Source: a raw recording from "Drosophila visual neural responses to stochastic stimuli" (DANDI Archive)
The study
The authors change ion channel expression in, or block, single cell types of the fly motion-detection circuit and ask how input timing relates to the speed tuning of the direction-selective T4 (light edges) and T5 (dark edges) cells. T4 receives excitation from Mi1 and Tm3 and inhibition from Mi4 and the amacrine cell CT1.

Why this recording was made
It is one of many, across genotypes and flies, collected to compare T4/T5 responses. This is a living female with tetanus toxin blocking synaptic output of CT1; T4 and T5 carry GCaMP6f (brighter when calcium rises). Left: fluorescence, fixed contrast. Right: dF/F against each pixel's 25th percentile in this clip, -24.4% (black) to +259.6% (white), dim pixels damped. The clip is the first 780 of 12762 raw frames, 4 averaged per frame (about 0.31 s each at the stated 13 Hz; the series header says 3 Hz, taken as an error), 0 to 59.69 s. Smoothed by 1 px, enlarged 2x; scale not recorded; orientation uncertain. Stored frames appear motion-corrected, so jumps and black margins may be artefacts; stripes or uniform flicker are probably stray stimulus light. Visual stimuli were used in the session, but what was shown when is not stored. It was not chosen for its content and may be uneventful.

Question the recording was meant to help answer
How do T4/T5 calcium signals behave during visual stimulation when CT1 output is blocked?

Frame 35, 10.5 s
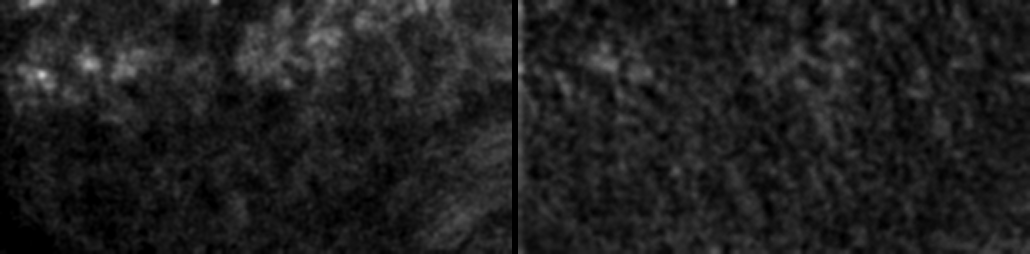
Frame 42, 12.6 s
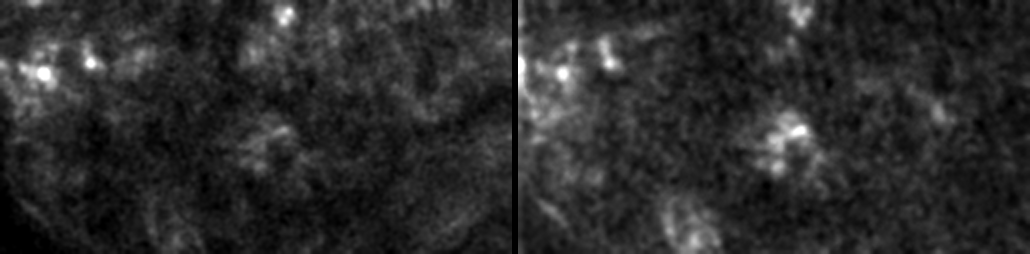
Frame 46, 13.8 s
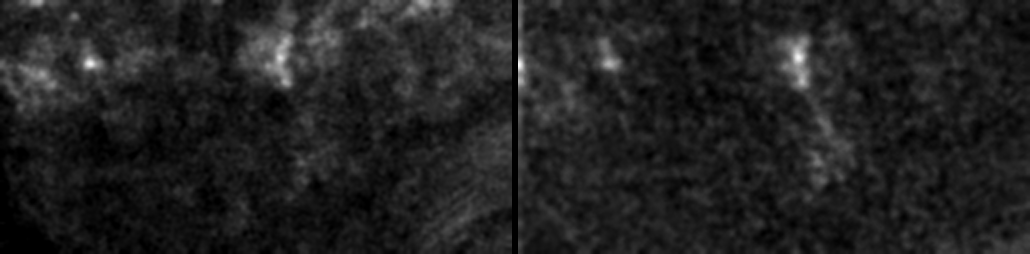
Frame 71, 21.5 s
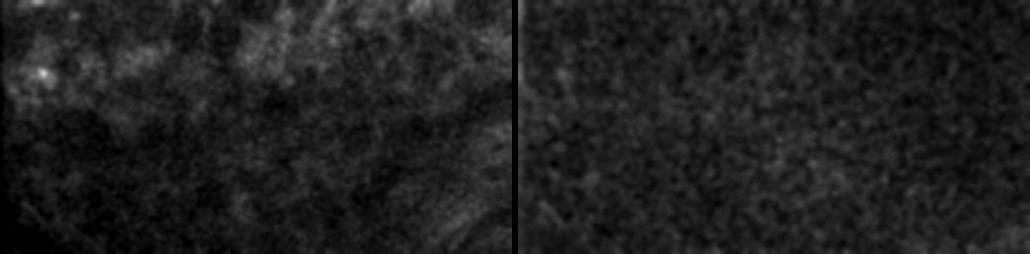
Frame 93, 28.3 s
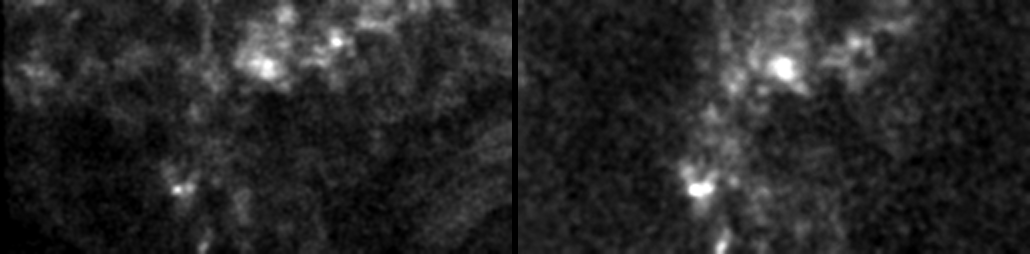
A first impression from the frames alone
Deep T4/T5 processes rise about one frame before the band cluster above them, three times. In three strips the deep member is raised one averaged frame (about 0.3 s) before its band partner. At 28.3 to 28.9 s the deep member also outlasts the band. Active spread along one small T4/T5 cell should take far less time. The fixed order therefore suggests different neurons (perhaps T4 versus T5, or different direction subtypes), a different calcium threshold or indicator level, or a stimulus reaching two receptive fields in turn. If T4 and T5 arbors are both in the plane, this could be an ON/OFF edge delay. The lead is seen in the frames; its cause is inferred.

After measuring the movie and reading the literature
Deep calcium lead is inconsistent; sideways sweeps explain part
In one fly's motion-vision area, deeper nerve processes clearly brightened before those above them in two of three reported events, but across 22 events the order was clear in only half, and sideways-sweeping activity explains part but not all of it.

What could not be tested comes first. There is no stimulus log, no layer identity, no 13 Hz data and no matched plane in another fly, so the cause remains inferred.

T4 and T5 neurons report local motion, each patch of neuropil viewing its own part of the world. The first reader saw deep processes brighten one averaged frame (0.31 s) before the band above in three strips, and proposed different neurons, ON/OFF delays, differing thresholds, or a stimulus reaching two receptive fields in turn.

The brightenings are real and not brain jumps. The lead approaches a frame in 2 of 3 events (0.70 and 0.83); the third is 0.25 for one deep patch and zero for another. At 28 s the deep site does outlast the band, but the chosen band partner lies about 40 pixels sideways, and the same-strip lead there is 0.22 frame.

Over this clip, deep led by more than 0.2 frame at 11 of 22 event times, was within 0.2 at 9 and lagged at 2, with a median near 60 ms; stricter peak pairing gave 8, 11 and 2 of 21. The order is thus inconsistent, but it does not demonstrably reverse at fixed sites: 40 of 152 pairs took both signs, whereas a fixed lag plus noise gives 33 on average and up to 44. At the 28 s deep site the lead was present in 4 of 4 events. These results go against a simple account in which only stimulus direction sets the order.

What is seen directly is sideways travel, rightward at frames 86-90 and 92-95 and leftward at 123-127. In 13 of 15 events, lag between deep and band patches varied with sideways offset in the direction of the sweep (rho 0.90), although the measures share patches. Same-strip lead did not follow the sweep significantly (rho 0.39, p 0.15). Sideways sweep therefore accounts for much of the 28 s event, not for every lead. That a moving stimulus crosses a retinotopic map is my inference (about 55%); the map itself is established.

If rows are scanned from the top, scan timing supplies about 0.12 frame; removing it leaves 13 of 22 positive, p 0.52. Scan direction is unknown. T4 versus T5, subtype or within-cell delays remain possible.

Five other movies could not provide a matched test, so repetition and any CT1 effect are untested. The source paper was not available; its record reports nothing of this kind. This is probably ordinary sequential activation, with a small unexplained bias in one fly.

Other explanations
1. Acquisition and averaging (about 22% as main cause of the net bias). If 127 rows are scanned from the top in about 77 ms, rows 60 apart differ by about 36 ms = 0.12 averaged frame, with lower rows seeming early. Removing 0.12 leaves a median of 0.075 frame, 13 of 22 positive, p 0.52. Scan direction and cropping are unknown, so this is conditional. It cannot by itself make A's 0.70 or B's 0.83.
2. T4 versus T5, ON versus OFF, or direction subtype at the same retinal place (about 12%). Not excluded; consistent with 4 of 4 leads at B. Layers in view are unknown.
3. Fixed within-cell delay, calcium threshold or indicator level (about 10%). Not excluded: a fixed lag plus noise reproduces the fixed-pair sign changes. Against: 9 of 22 event times within 0.2 and 2 lagging, and band B at 99-100 without deep B. A thin process joins a deep and a band site at frames 44-48, so some pairs may be one cell.
4. CT1 block (about 1%): no matched test.
5. Motion, splice or noise for A-C: unlikely.

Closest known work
Nearest opened: PMC6797552 (passages): T4 and T5 paths keep retinotopy and the antero-posterior axis inverts between medulla and lobula. Same: gives a way for two zones in one plane to be reached at different times. Differs: anatomy only.
PMC5582866 (passages): columnar, retinotopic neuropils; T4/T5 dendrites in medulla and lobula, axons in four direction-specific layers. Differs: no deep/band latency.
PMC5047565 (passages): T4/T5 terminal activity maps change with motion direction. Differs: no latency map.
PMC13211874 (passages): T4/T5 GCaMP6f with moving ON/OFF edges; C2 or C3 block alters T4 timing. Differs: not CT1, another laboratory.
PMC5737883 (passages): T4 and T5 dendrites separated by ROI position. Differs: no deep/band latency.
PMC9474608: not available.
Left as new: only an unexplained, small and inconsistent same-strip bias in one clip.

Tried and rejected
My earlier claim that the order reverses at fixed sites was withdrawn: 40 of 152 does not exceed a fixed-lag noise null (mean 33.4, maximum 44). Loose grid pairing mixed unrelated events; replaced. Named-pair cross-correlation is too coarse alone. Linear plane fits are poor (R2 0.04-0.76), so no wave speed is claimed.
Could processing produce it? Averaging four frames and 1 px smoothing cannot create a 0.7-0.8 frame order, but turn sub-frame leads into apparent whole-frame ones (as at C) and limit lag precision (jitter SD about 0.17 frame). Scan-row timing could make about 0.12 frame. The excerpt, 780 of 12,762 raw frames, limits the count; the three events were picked by eye.

